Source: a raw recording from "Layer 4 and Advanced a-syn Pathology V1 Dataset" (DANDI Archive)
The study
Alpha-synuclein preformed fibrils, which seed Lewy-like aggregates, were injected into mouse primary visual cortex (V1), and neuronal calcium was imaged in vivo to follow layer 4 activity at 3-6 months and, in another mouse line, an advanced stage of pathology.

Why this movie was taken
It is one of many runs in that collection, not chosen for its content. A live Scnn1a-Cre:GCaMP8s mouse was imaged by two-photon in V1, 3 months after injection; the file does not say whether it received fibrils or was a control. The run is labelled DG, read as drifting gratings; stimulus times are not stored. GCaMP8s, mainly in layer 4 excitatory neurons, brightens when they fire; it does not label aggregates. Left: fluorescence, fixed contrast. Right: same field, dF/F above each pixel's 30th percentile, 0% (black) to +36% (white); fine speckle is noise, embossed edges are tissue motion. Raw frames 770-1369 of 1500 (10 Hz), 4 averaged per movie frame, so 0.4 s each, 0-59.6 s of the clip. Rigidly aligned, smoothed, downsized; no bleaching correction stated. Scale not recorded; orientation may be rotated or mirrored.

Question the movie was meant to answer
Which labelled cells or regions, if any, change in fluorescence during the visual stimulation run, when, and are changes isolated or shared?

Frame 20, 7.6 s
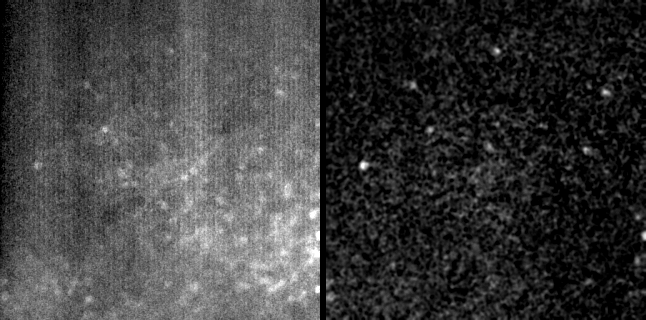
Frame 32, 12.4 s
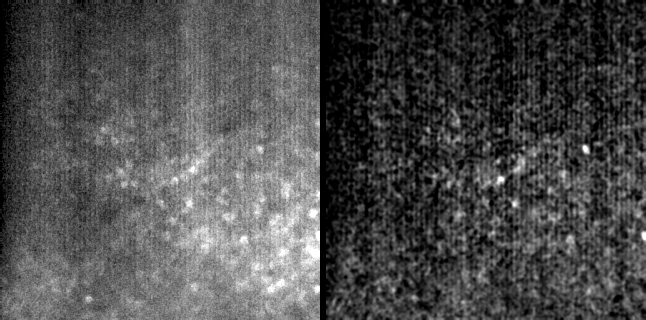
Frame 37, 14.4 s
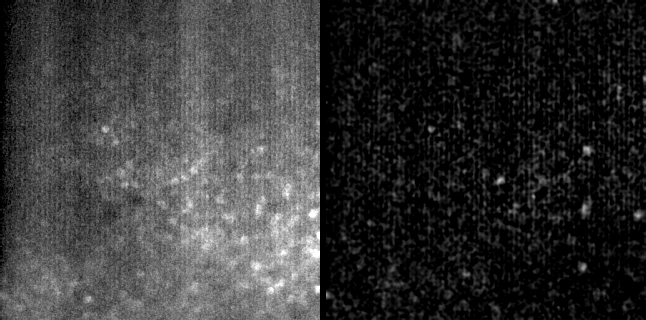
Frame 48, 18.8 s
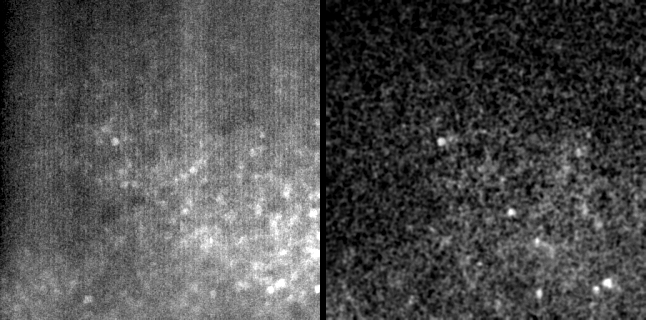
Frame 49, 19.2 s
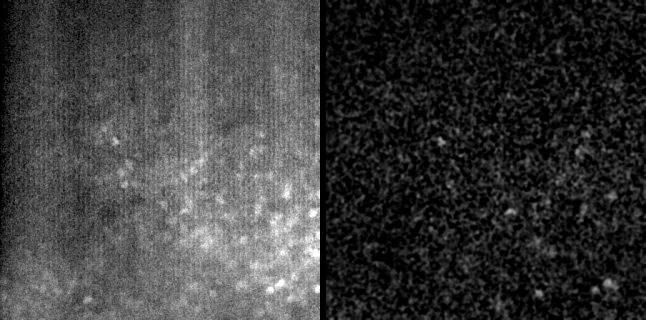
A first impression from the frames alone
A firing order seen near 4.8-5.6 s appears again about 31.6 s later. Seen: the middle neuron is lit at about 4.8 s, two of the edge trio fire at 5.2 s, and a scattered set rises from 5.6 s. Later the same middle neuron fires at 36.4 s, the same edge pair at 36.8 s, and a scattered set is up at 37.2 s. At least four scattered cells seem to sit at the same places at 6.8 and 37.2 s: the sparse-margin cell, two in the upper sparse region and one toward the opposite upper side. Known: repeated stimuli and spontaneous ensembles can both replay ordered activity in V1. Inference: a recurring grating sequence of about half a minute, or an intrinsic sequence triggered by movement. The notes mention recurring members but not the matching order and lag. The lag was chosen after looking, and some activity does not repeat at it: the 12.4-14.4 s event has no counterpart near 44-46 s, and the cell active at 30 s is silent near 0-3 s.

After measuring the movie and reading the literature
Two bursts during image shifts, no replayed order
Two bursts of visual-cortex activity about 31 seconds apart shared only a few cells and no demonstrable firing order, and both came while the image was sliding sideways, probably because the mouse moved.

The first reader saw two bursts about 31.6 s apart that seemed to run in one order. The bursts are real, but the order fails its tests. Onset ranks of shared cells are not significantly related at any of four thresholds. Of the edge trio, one cell clearly returns, one is weak and one absent; the "middle neuron" fires hardest at 48 s, with no sequence after it. Running and stimulus records, needed to name a cause, do not exist in the file.

What survives is narrow. Population vectors in frames 11-19 and 90-98 are alike (0.30, p=0.002), but this rests largely on two cells; without them p=0.14. Three of 49 regions are active for at least two frames in both bursts, against 3.5 expected from 9 and 19. So a few cells return, while membership as a whole overlaps no more than chance. No 31.6 s structure remains outside burst 1 (rank 13 of 80).

Timing follows displacement of the tissue. Fixed sensor stripes show sideways shifts in three bouts, frames 12-16, 32-39 and 88-95, plus frame 61. With every region masked, the tissue is displaced 1.56 px in these frames and about 0 elsewhere, so bright cells did not create the shift. All three bouts hold a burst of 7 or more cells, and no other burst is that large. Active cells average 5.2 per displaced frame against 1.1 (p=0.013), and this survives dropping any one bout (p=0.007-0.036). Displacement peaks at frames 16 and 94, 78 frames apart, close to the reported 79.

Several results count against movement as a full account. The middle bout used other cells. Two four-cell events lack sideways shift, vertical shift alone is not a significant predictor (p=0.073), and displacement does not clearly precede activity. A blur index did not track activity here. Gratings may choose the cells; that is untested.

Processing could matter in two ways. Averaging four frames limits order to 0.4 s steps. Residual shift and unmeasured axial motion could make the brief trio flash. They do not readily explain the scattered set, still bright in frames 22-27 after measured shifts end. The clip covers 600 of 1500 raw frames, so periodicity in the whole run is unknown.

Five other movies do not decide it. The nearest opened paper, PMC5030095, already shows layer 4 excitatory cells responding to locomotion during visual stimulation. Nothing new is established: one clip, one mouse, three bouts.

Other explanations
1) Gratings drove the bursts, with or without movement gating: about 25%. For: different cells in different bursts is what different gratings would give; two cells returning fits one grating repeated. Against: no lag-79 structure outside burst 1 (rank 13 of 80); large bursts fall in displacement bouts. Untested, since stimulus times are missing. 2) In-plane or axial motion making cells appear: about 8% for the scattered set, clearly higher for the one-frame trio flash, which falls in displaced frames. Against, for the scattered set: sideways shift ends at frame 16 and vertical fill at frame 21, yet the set is still bright in frames 22-27. Axial motion cannot be measured. 3) Chance coincidence of independent cells: about 4%. For: overlap at chance in the full set. Against: two cells fire strongly only in the two bursts; block similarity p=0.002. 4) A stored ordered sequence replayed: about 3%. For: cluster then scattered set in both. Against: onset ranks not significant at any of four thresholds, leader fires alone at 48 s, one of three trio cells clearly repeats.

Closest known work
Nearest opened: PMC5030095 (passages). 47% of V1 excitatory cells were locomotion-responsive during visual stimulation, and layer 4 resembled layer 2/3. Same: layer 4 excitatory activity rising in a subset with (here inferred) movement. Differs: running was measured there. Nothing established here is left as new. PMC5289925 (opened, only the abstract passage returned): most V1 neurons keep a stable, distinct locomotion modulation over 14 days. PMC8643497 (opened, passages): fibril-seeded mice, hyperactive and more synchronous layer 2/3 in somatosensory cortex; no movement replay in the passages read. Not opened, abstracts only: PMC9905016, sound-evoked V1 activity predicted by small body movements; PMC10212951, stimulus-specific rank-ordered sequences in monkey visual cortex.

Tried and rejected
31.6 s periodicity of the population: rejected. Shared-cell enrichment: at chance. Onset rank order: not significant. Registration biased by bright cells: rejected with ROIs masked. Duplicate frames: none (smallest difference 14.2 grey levels, median 14.6). Saturation: 0.008% of dF/F pixels. Detection control: 49 positive ROIs against 2 negative-going peaks. Failed or unusable: field matching; first residual-shift code (replaced); stripe method in other movies (noise values). The blur index correlated with active fraction in 4 of 5 other movies (0.23-0.31) but not here (0.05) and not in rec_16239089 (-0.02); activity itself changes that index, so I do not count it.

